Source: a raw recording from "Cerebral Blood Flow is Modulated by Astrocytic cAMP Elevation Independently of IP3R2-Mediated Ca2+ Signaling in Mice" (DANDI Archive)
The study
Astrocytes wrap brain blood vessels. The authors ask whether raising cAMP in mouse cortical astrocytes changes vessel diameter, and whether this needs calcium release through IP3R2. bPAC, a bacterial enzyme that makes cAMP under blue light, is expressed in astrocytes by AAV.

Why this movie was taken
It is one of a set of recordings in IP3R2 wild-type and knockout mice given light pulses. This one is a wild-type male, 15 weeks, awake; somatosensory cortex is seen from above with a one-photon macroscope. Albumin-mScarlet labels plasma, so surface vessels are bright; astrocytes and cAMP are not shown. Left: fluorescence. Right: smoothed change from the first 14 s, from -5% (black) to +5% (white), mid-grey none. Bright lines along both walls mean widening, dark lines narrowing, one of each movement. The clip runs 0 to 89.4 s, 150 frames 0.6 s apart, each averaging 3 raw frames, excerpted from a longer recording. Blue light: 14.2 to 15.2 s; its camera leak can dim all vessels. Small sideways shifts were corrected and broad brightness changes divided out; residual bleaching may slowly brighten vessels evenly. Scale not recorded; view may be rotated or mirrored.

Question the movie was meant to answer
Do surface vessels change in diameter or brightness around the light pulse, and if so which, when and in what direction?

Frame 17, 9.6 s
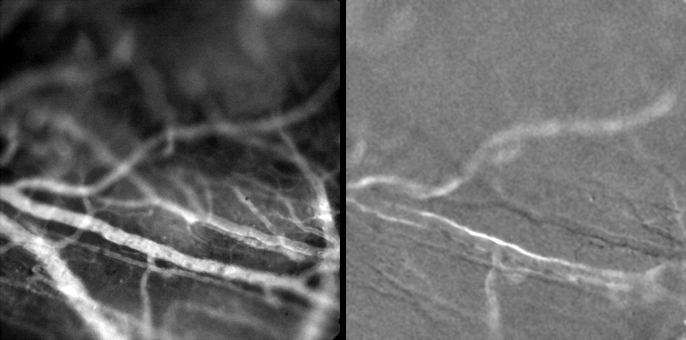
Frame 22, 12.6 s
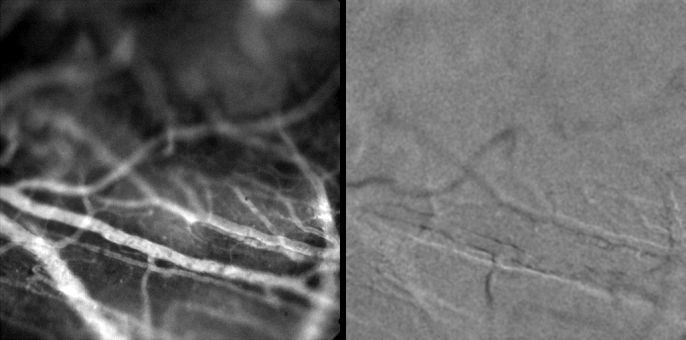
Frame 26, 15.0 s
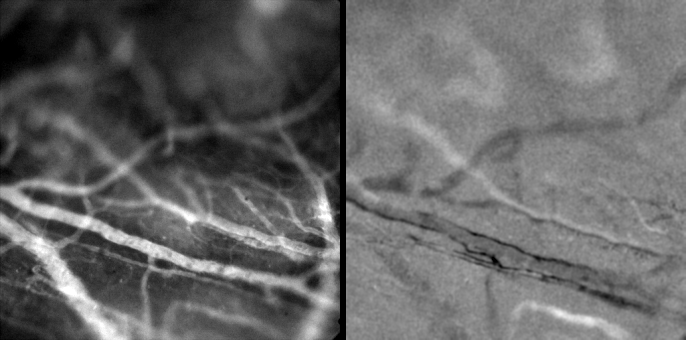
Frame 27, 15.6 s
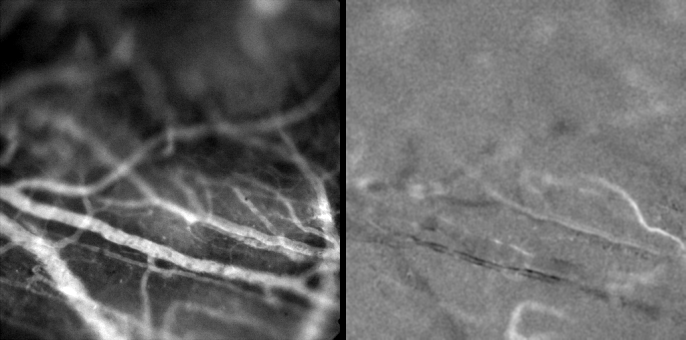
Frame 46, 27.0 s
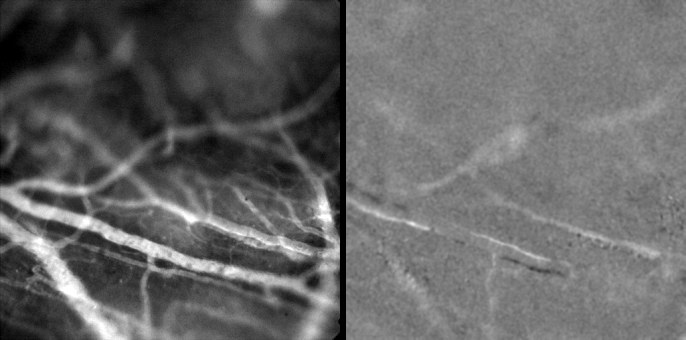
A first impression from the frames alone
The state during the light pulse closely copies a spontaneous state seen later. Seen: at 15.0 s both trunk walls and the thin neighbour are dark while the oblique and looping vessels are bright. At 33.0 s, with no light, almost the same map returns, and the dark trunk and neighbour lines return at 61.2 and 86.4 s. Light leak would not brighten selected vessels. Inference: the pulse coincided with, or triggered, a pre-existing whole-network mode such as startle or movement, rather than a new cAMP-specific vascular state.

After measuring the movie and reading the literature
Vessel pattern at light pulse keeps returning
The pattern of narrowing and brightening vessels seen as the blue light ended returned at least seven times later in the dark, but never in full before the light, so it is not unique to the pulse, while whether it was there beforehand is untested.

The test that would settle the cause, unpulsed and bPAC-free recordings with behaviour, could not be run. What follows rests on one pulse in one movie.

The first reader noticed that as the blue pulse ended the trunk and a thin neighbour were dark while an oblique and a looping vessel were bright, and that this map came back later. The pixels bear this out. The 15.0 s map correlates with 33.0 s at r=0.57 as displayed, and the match holds in each image half. With stray light removed it returns in 7 separate unlit episodes, or 13 with slow drift removed too.

It is not a special likeness: about a fifth of frames find a better match of their own, or most do if drift is left in. Nor is it a lasting state: at 14.4 s the oblique vessel is not yet bright, and at 16.2 s the map is reversed. Part of the darkness is optical, since contrast of all structures falls by 2.9% and then 1.7% as extra camera light would cause. Four of five other movies clearly show the same. Beneath it the trunk narrows by 2-3% and rebounds by 3-5%, within its usual range.

So the map is not unique to lit frames. But 'pre-existing' goes too far. All clear repeats follow the pulse. The looping vessel was nearly quiet beforehand, jumped at the pulse and stayed active. With only 24 earlier frames this absence could be chance (0.05-0.24 depending on filtering), and overall activity did not rise.

Ordinary vasomotion is still the simplest account: it is known to be episodic and patchy in awake mouse cortex (PMC12361817), and the leak-free before/after change in this movie is unremarkable (p=0.36). A light-triggered arousal response is a serious rival. A close study saw LED-evoked arteriole widening in opsin-free controls (PMC10487464), and arteries widen after the pulse in another recording of this mouse and in a knockout. Six movies together give p=0.011, falling to 0.11 one frame later. Movement was not seen, startle not recorded.

Averaging three frames could alias heartbeat or breathing, and the short excerpt limits the baseline. The source paper was not found; only its record was read. The useful lesson is a caution: one map at pulse onset cannot be called evoked, nor its later repeats called spontaneous.

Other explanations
1. The awake mouse sees the light and arousal resets or starts the pattern (about 28%). For: opsin-free controls widen to the LED in PMC10487464; trunk rebound of 3-5% at 28-30; widening in other5 and knockout other4; the largest step near the pulse has p=0.03, 0.007, 0.03, 0.20, 0.15, 0.24 in main and others 2-6, but includes lit frames; leak-free p combine to 0.011 at frames 27-28. Against: 0.11 one frame later; this movie p=0.36; state at 15.0 s is narrowing; no sideways shift; no behaviour data.
2. bPAC/cAMP changes vessel dynamics from the pulse on (about 7%). For: the loop vessel becomes active at the pulse and stays so, and cAMP may outlast the light, so later frames are not proven unstimulated. Against: onset within a second and reversal by 16.2 s; no rise in overall activity.
3. Leak or brain movement as main cause (about 5%). Leak explains dark fill but correlates only 0.18 with frame 26 (0.46 at 25). Oblique brightening without widening (width -0.7%) leaves a focus change possible for that vessel.
Processing: averaging 5 Hz frames by three can alias heartbeat or breathing into the roughly 0.28 Hz peak, and this was not excluded; one- to two-frame loop transients are under-sampled. Dividing out broad brightness turns added light into vessel dimming. The excerpt (raw frames 255-704 of 1600) leaves only 24 pre-light frames, which by itself could produce the lack of earlier matches. Referencing to the first 14 s does not alter the SD comparison.

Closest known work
PMC10487464 (opened at passages) is nearest: mScarlet-albumin, awake mice, thinned skull, macroscope, blue LED; controls without opsin widened arterioles by 17.9% against 14.5%, ascribed to seeing the LED and startle. Differs: Opto-alpha1AR, averages of arterioles, no whole-field map matching, widening rather than narrowing at 15.0 s. PMC12361817 (opened at passages): resting vasomotion at 0.05-0.25 Hz in awake mouse cortex is episodic, patchy and arises in arterial walls. Differs: laser speckle, no pulse. PMC4686123 (abstract only): optogenetic light reaches the retina and alters behaviour; no vessels. Left as new: only the map-level resemblance in one movie, and the unexplained start of loop transients at the pulse.

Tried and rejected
Leak as sole cause: rejected. Residual sideways motion: none at the pulse. Lasting change from just before to just after the pulse in this movie (longer means at the 68th percentile): none detected. Unusually exact copy: rejected. Local coincidence in one vessel: rejected. A general rise in activity after light: not found. 'Present in full before the light': not confirmed. Width traces of the faint upper and oblique vessels are noisy.

